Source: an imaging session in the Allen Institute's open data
# Cells that fill the pauses: running changes which visual cortex neurons fire between stimuli

A blank grey screen is usually treated as the baseline of a vision experiment. In the upper layers of this mouse's primary visual cortex (V1), it had cells of its own. About one neuron in thirteen fell quiet during moving stripes and became active again in the pause that followed, until the next stripes cut it off.

For about half of these neurons, it mattered what the animal was doing. One group filled the pauses while the mouse ran, and a smaller one while it sat still. The running group resumed firing within about half a second, whereas the resting group built up until the pause ended.

## The circuit and the experiment

Excitatory neurons in layer 2/3 of V1 receive visual signals relayed from the thalamus through layer 4, and pass their output to other cortical areas. They also receive signals about movement and arousal, and they are held in check by several kinds of inhibitory neuron. Their firing reflects the balance of these inputs.

A three-month-old female mouse expressed the calcium indicator GCaMP6f in upper-layer excitatory neurons of the Cux2 line. A two-photon microscope followed 637 cells about 11 times a second at four sites in V1. Each site was imaged at about 140 µm deep and again at 226 to 258 µm. The mouse was head-fixed on a running disc and had no task.

Ten minutes of small flashed patches revealed receptive fields in 30% of the cells, and showed that the four sites viewed places spread over about 75° of the horizontal visual field. Then came 1,500 large drifting gratings at 80% contrast, combining four directions 45° apart, five spatial frequencies (stripe fineness, 0.02 to 0.32 cycles per degree) and five temporal frequencies (1 to 15 Hz). Each lasted 1 s and was followed by a grey gap of 1.25 s. The order was random, but the rhythm never varied.

The mouse ran on 522 trials, typically at 34 cm/s, and rested on 746. Activity is given in SD units, meaning standard deviations of each cell's own fluorescence over the session. Averages are small because most cells are silent on most trials. Bands and bars in the figures are standard errors across trials.

## 1. Eight percent of the cells come on in the gap

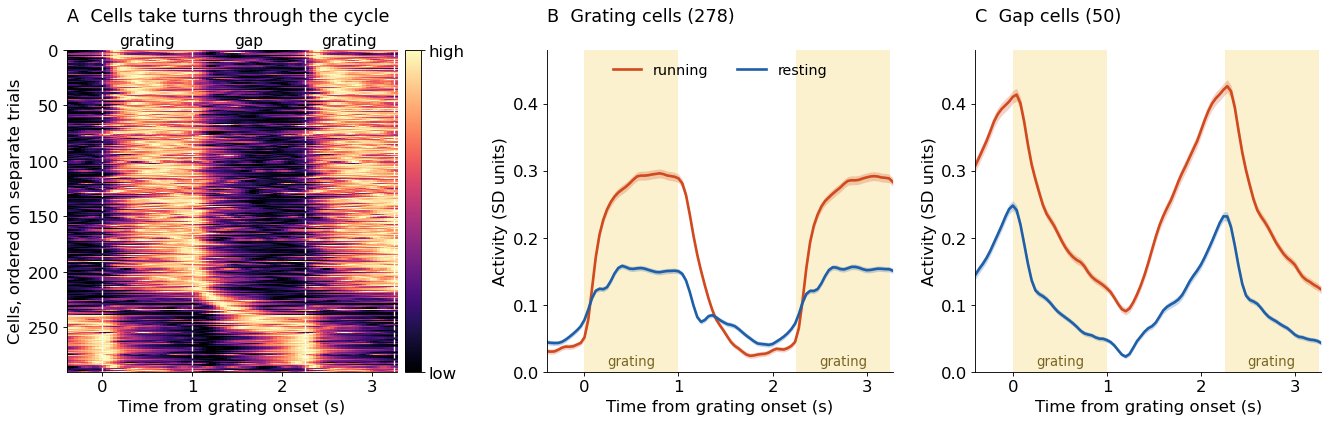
The largest class of cells behaved as expected: 278 (44%) were more active during gratings than at the end of the gap. Thirteen cells (2%) responded briefly when a grating vanished. In another 50 (8%), called gap cells here, fluorescence reached its minimum about 0.2 s after a grating ended and then climbed until the next one appeared. They were equally common at both depths, 8% at each, and occurred at all four sites.

The count depends on where the line is drawn, from 26 cells with a very strict criterion to 83 with a lenient one. The pattern itself is secure. With trial times scrambled, at most one cell qualified, and all 34 cells that qualified on alternate trials climbed on the remaining trials too.

A rise before a stimulus could simply mean that the clocks were misaligned. However, the cells carried no information about which grating was coming, and began to distinguish gratings only within the first tenth of a second after onset. Nor did the pattern come from the neuropil, the mesh of fibres around each cell. Forty-six of the 50 cell bodies were brighter late in the gap than during gratings even before background light was subtracted, whereas the surrounding neuropil was usually dimmer.

The smooth ramp is an average. In the clearest examples, single gaps held either a burst or nothing. Across the class, bursts began about as often in mid-gap as at its end, so part of the later climb reflects calcium signals that linger and add up.

Neurons that are suppressed by contrast have long been known in the visual system. The probable mechanism here is that gratings inhibit these cells more than they excite them. In other work, high-contrast gratings drove somatostatin-expressing inhibitory neurons strongly, while Cux2 neurons as a population responded better to low contrast than to high (Millman et al., 2020, eLife). Gap cells may be the extreme of that tendency. Their suppression was not absolute: the slowest gratings left them about twice as active as fast ones did, and ten of them were excited by at least one grating.

## 2. Running and rest recruit different gap cells

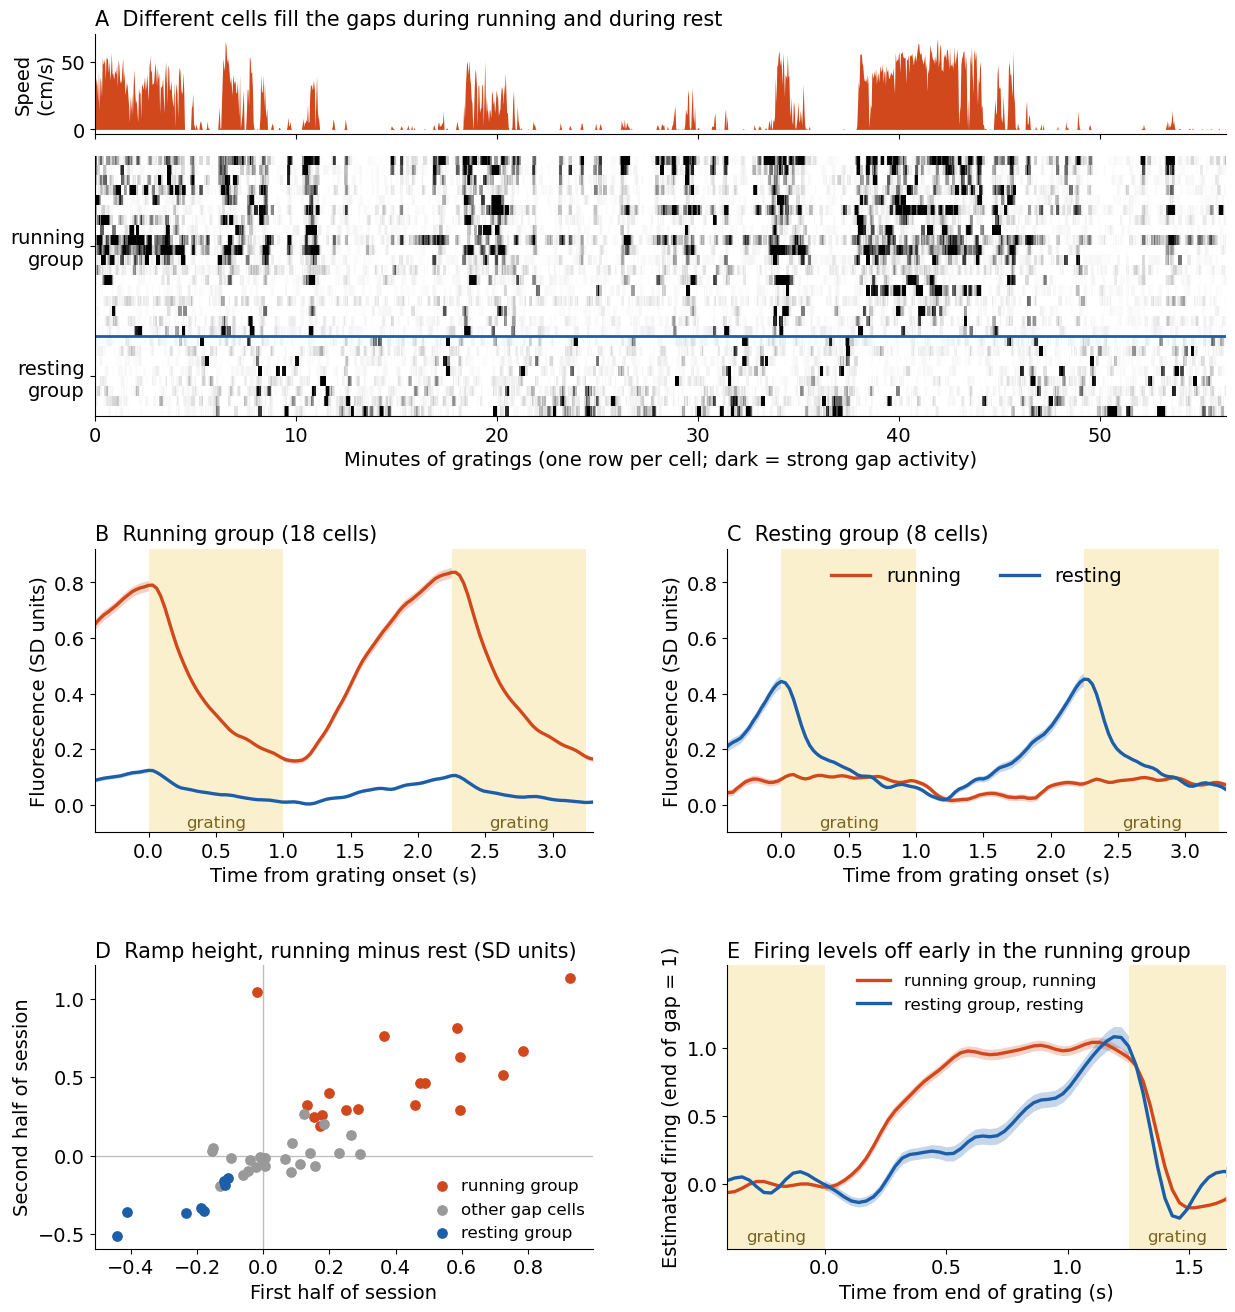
As a class, gap cells were about twice as active at the end of a running gap as of a resting one. Eighteen of them climbed much more during running. Their ramp height, the activity at the end of the gap minus that during the grating, was 0.50 SD when the mouse ran and 0.06 when it rested. Eight others did the opposite, with a height of 0.26 at rest and −0.02 during running. The remaining 24 had no clear preference, so the two groups may be the ends of a continuum.

The preferences held across the hour. They correlated at 0.81 between the two halves of the session, and a preference found in one half had the same sign in the other in 41 of 43 cases. When the running record was shifted in time, fewer than one cell on average fell into either group. The groups were intermingled within the same sites.

They also differed in timing. Fluorescence was halfway up about 0.6 s after the grating ended in the running group, and at 0.9 s in the resting group. Firing, estimated by allowing for the slow decay of each cell's calcium signal, differed more sharply (panel E, where zero is the level during the grating). The running group was halfway back by 0.3 s and levelled off by 0.6 s. The resting group reached halfway only at 0.8 s and kept rising to the end of the gap.

Neither group fired as a unit. A typical member of the running group was clearly active in 14% of running gaps, and one of the resting group in 7% of resting gaps. Members of a group were almost uncorrelated from one gap to the next.

The running group was not merely tracking changes of pace. Its ramp was 0.43 SD when the mouse slowed during the gap and 0.53 when it sped up. Both groups kept their ramps on trials without rapid eye movements. Pupil size did not explain the exchange either. On 45 resting trials when the pupil was nearly as wide as in running, the resting group still climbed (0.27) and the running group barely did (0.06).

Layer 2/3 neurons are known to receive opposing influences from locomotion and from visual motion (Jordan and Keller, 2020, Neuron). A cell excited by running and inhibited by moving stripes would behave like the running group, firing when the legs move but the scene does not. The resting group would need a different combination, inhibited by gratings and also by running. Both wiring schemes are guesses, since no inputs were measured here.

## 3. The climb looks more like recovery than expectation

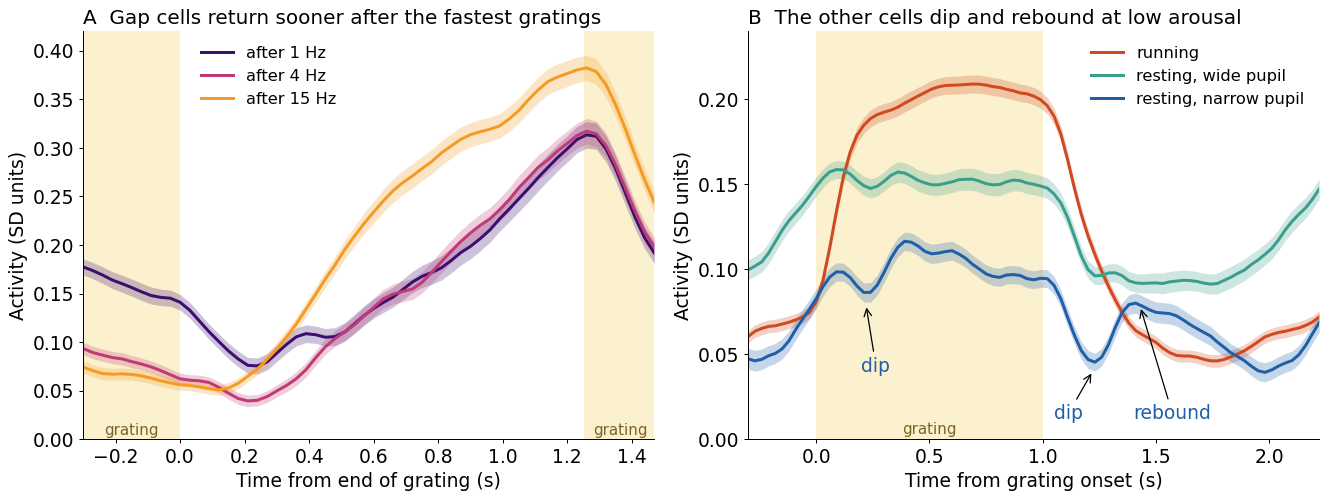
A signal that peaks just as a predictable stimulus arrives invites the idea that the cortex is expecting it. The early plateau in the running group's firing already argues against that. Three more observations favour a plainer account, in which the cells are recovering from the previous grating.

First, the ramp needed no practice within the session. The gap cells' average rose in each of the first five gaps, during which the mouse was running. Whether it had met this rhythm on earlier days is unknown.

Second, the timing depended on the grating that had just ended, although the next was always due at the same moment (panel A). Gap cells were halfway up 0.58 s after a 15 Hz grating, but 0.88 s after a 1 Hz grating. In mid-gap, 43 of the 50 were more active after the fastest gratings than after the slowest. The difference lay mostly at the fast end, since recovery after 4 Hz was much like that after 1 Hz. Fast gratings may leave less inhibition or adaptation behind, or may trigger a stronger rebound.

Third, the cells did not need an approaching stimulus. In the minute after the last grating, with the mouse at rest, 39 of the 50 were more active than during gratings on the preceding resting trials. The typical cell was about as active as at the end of a gap (0.11 against 0.14 SD), and a few were far more active.

Some evidence points the other way. Ramps were smaller over the first 20 gaps (0.14 SD) than on running trials overall (0.24). They also grew modestly between the halves of the session, from 0.10 to 0.14 SD at rest. The mouse itself may have picked up the rhythm, because it slowed by 1.8 cm/s over the last 0.4 s before a grating, whereas in the earliest trials it was still accelerating at that point. With a fixed gap, a contribution from expectation cannot be excluded, especially in the late-rising resting group.

Ramps before familiar images have been described as common in VIP inhibitory neurons and rare in excitatory cells (Garrett et al., 2020, eLife). A study that varied the intervals found ramps even in naive mice and attributed them to relaxation from the previous stimulus (Huang et al., 2026, Science Advances). This session is consistent with that reading, and adds that behavioural state helps select the cells that do it.

## 4. At low arousal the network dips and rebounds

The rest of the population also had a state-dependent time course (panel B above). During running, it rose promptly with each grating and decayed smoothly afterwards. In the third of resting trials with the narrowest pupil, it dipped about 0.2 s after the grating appeared. It dipped again 0.2 s after the grating vanished, and rebounded to a peak at 0.4 s.

That rebound was small, 0.029 ± 0.006 SD, but widespread. It appeared in seven of the eight imaging planes, in the neuropil as well as the cells. It was clear after coarse stripes (0.07 SD) and barely present after fine ones (0.01). It was absent from the cells on resting trials with the widest pupil (−0.004 ± 0.005). At rest, this wider population also drifted upward late in the gap, so the gap cells are the clearest cases of a broader tendency.

A dip that follows both the appearance and the disappearance of a pattern suggests that an abrupt change can trigger a wave of inhibition in the quiet cortex. It may be related to the roughly 5 Hz oscillation that familiar visual stimuli evoke in mouse V1 (Gao et al., 2021, Journal of Neuroscience). The imaging was too slow to establish a rhythm, however, and such oscillations have also been reported at high arousal.

## 5. Running doubles visual responses, but a wide pupil alone does not

Among 341 reliably tuned cells outside the gap class, responses to preferred gratings were 2.1 times larger during running than at rest (95% interval 2.0 to 2.3). Of these cells, 79% increased, and the effect was similar in both halves of the session. Cells preferring 1 Hz gained 2.4-fold, whereas the 33 cells preferring 15 Hz gained only 1.3-fold.

Arousal without movement did something different. At rest, a pupil about 40% wider went with only a 1.1-fold change in the selective response, while activity during non-preferred gratings rose from 0.04 to 0.07 SD. On the few trials where pupil sizes overlapped, running still raised responses about 1.5-fold. In this mouse, pupil-linked arousal mainly raised the background, and most of the amplification went with locomotion.

Running also sharpened the difference between stimulus and pause. Across all cells, activity during gratings rose from 0.12 SD at rest to 0.20 during running. Activity at the end of the gap averaged just under 0.10 in both states, although at rest it ranged from 0.05 with a narrow pupil to 0.14 with a wide one. The gain in information was more modest. The population identified which of the 100 gratings had been shown on 61% of resting trials and 69% of running trials, against 1% by chance.

Amplification by running is well known and is often attributed to release from inhibition. That account is incomplete, because all three major inhibitory classes become more active during running when a stimulus is present (Pakan et al., 2016, eLife). Added excitation or neuromodulation probably contributes.

## 6. Neighbours are barely more alike than distant cells

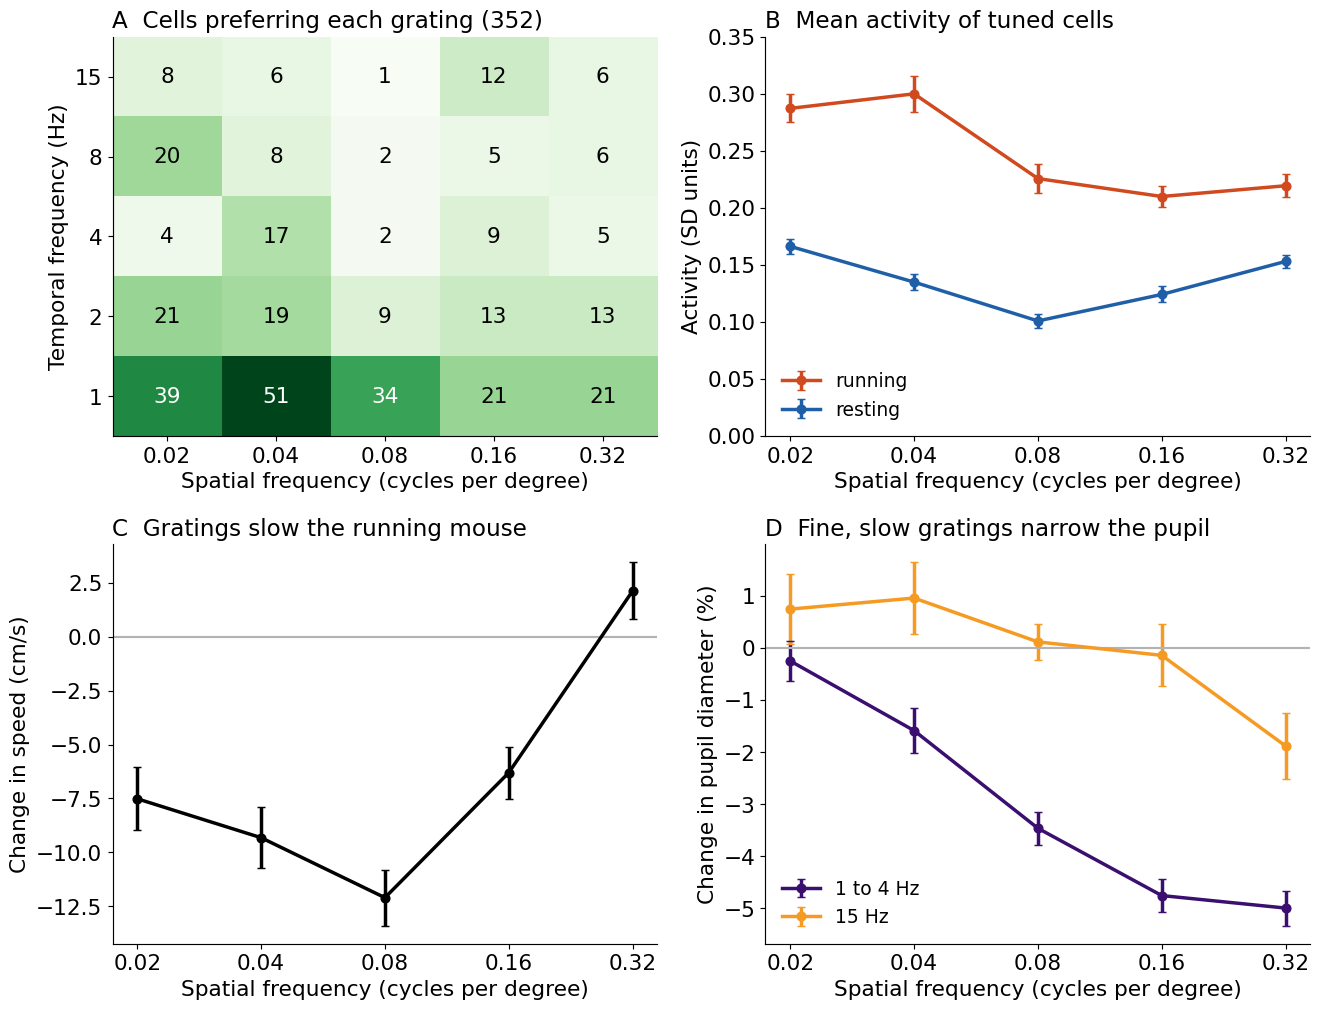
Eighty percent of the cells distinguished among the gratings, and 352 had tuning that repeated well across trials. These were highly selective, typically giving more than half their best response to about four of the 100 gratings. Nearly half (47%) preferred the slowest temporal frequency. The two coarsest stripe widths were preferred by 55% and the two finest by 32% (panel A).

Unexpectedly, the middle spatial frequency, 0.08 cycles per degree, drove the resting population least: 0.10 SD, against 0.17 for the coarsest stripes and 0.15 for the finest (panel B). During running there was no such trough, and the three finest widths were about equally effective. The earlier patches had that same middle spatial frequency, but the resting trough persisted into the last third of the session, which argues against short-lived adaptation. It could reflect separate coarse and fine input channels, or particularly strong surround inhibition at this scale.

Position said little about tuning. Cells 25 to 100 µm apart had tuning correlations averaging 0.06, compared with 0.03 beyond 200 µm and 0.04 between sites. Their trial-to-trial fluctuations correlated at 0.04, 0.03 and 0.02 respectively. The local excess was above chance but slight, and neighbours shared a preferred direction no more often than chance. This fits the intermixed organisation known in rodent V1, where adjacent cells sample different inputs.

Depth mattered a little. Of the deeper tuned cells, 53% preferred 0.08 cycles per degree or finer, against 40% of the shallower ones. Deeper cells also reached half their response later, at 0.32 s against 0.24 s. Their calcium signals decayed more slowly at three of the four sites, so this delay need not reflect the order of firing.

## 7. The legs and the pupil have their own stripe preferences

The mouse had no task, yet it reacted to the gratings. From a starting speed of about 40 cm/s, it slowed by 12 cm/s for stripes of 0.08 cycles per degree, and did not slow for the finest stripes (panel C). Two of the drift directions cost 9 to 10 cm/s and the other two about 3. Both patterns appeared in each half of the session.

The pupil followed another rule (panel D). Fine gratings drifting at 1 to 4 Hz narrowed it by 4.8%, and coarse ones by less than 1%. A small brightness change on the monitor cannot be ruled out as the cause. Either way, pupil size here was partly a visual response as well as a sign of arousal.

Overall activity in layer 2/3 did not predict the braking. During running, the stripes that slowed the mouse most and those that did not slow it drove the tuned cells almost equally, at 0.23 and 0.22 SD. The braking may depend on a particular subset of cortical cells. Its dependence on direction also fits a subcortical reflex to whole-field motion, and this recording cannot choose between the two.

## What this session adds

These results come from one mouse, and the resting group is only eight cells. The cells' excitatory identity rests on the genetic line, and calcium signals miss some spikes and exaggerate bursts.

Within those limits, the grey screen was an active condition for this circuit. Gratings pushed some cells down as they drove others up, and which of the suppressed cells returned depended partly on locomotion. Their return took about half a second in the running group and the whole gap in the resting group. Gaps of unpredictable length would test whether any of it is expectation.

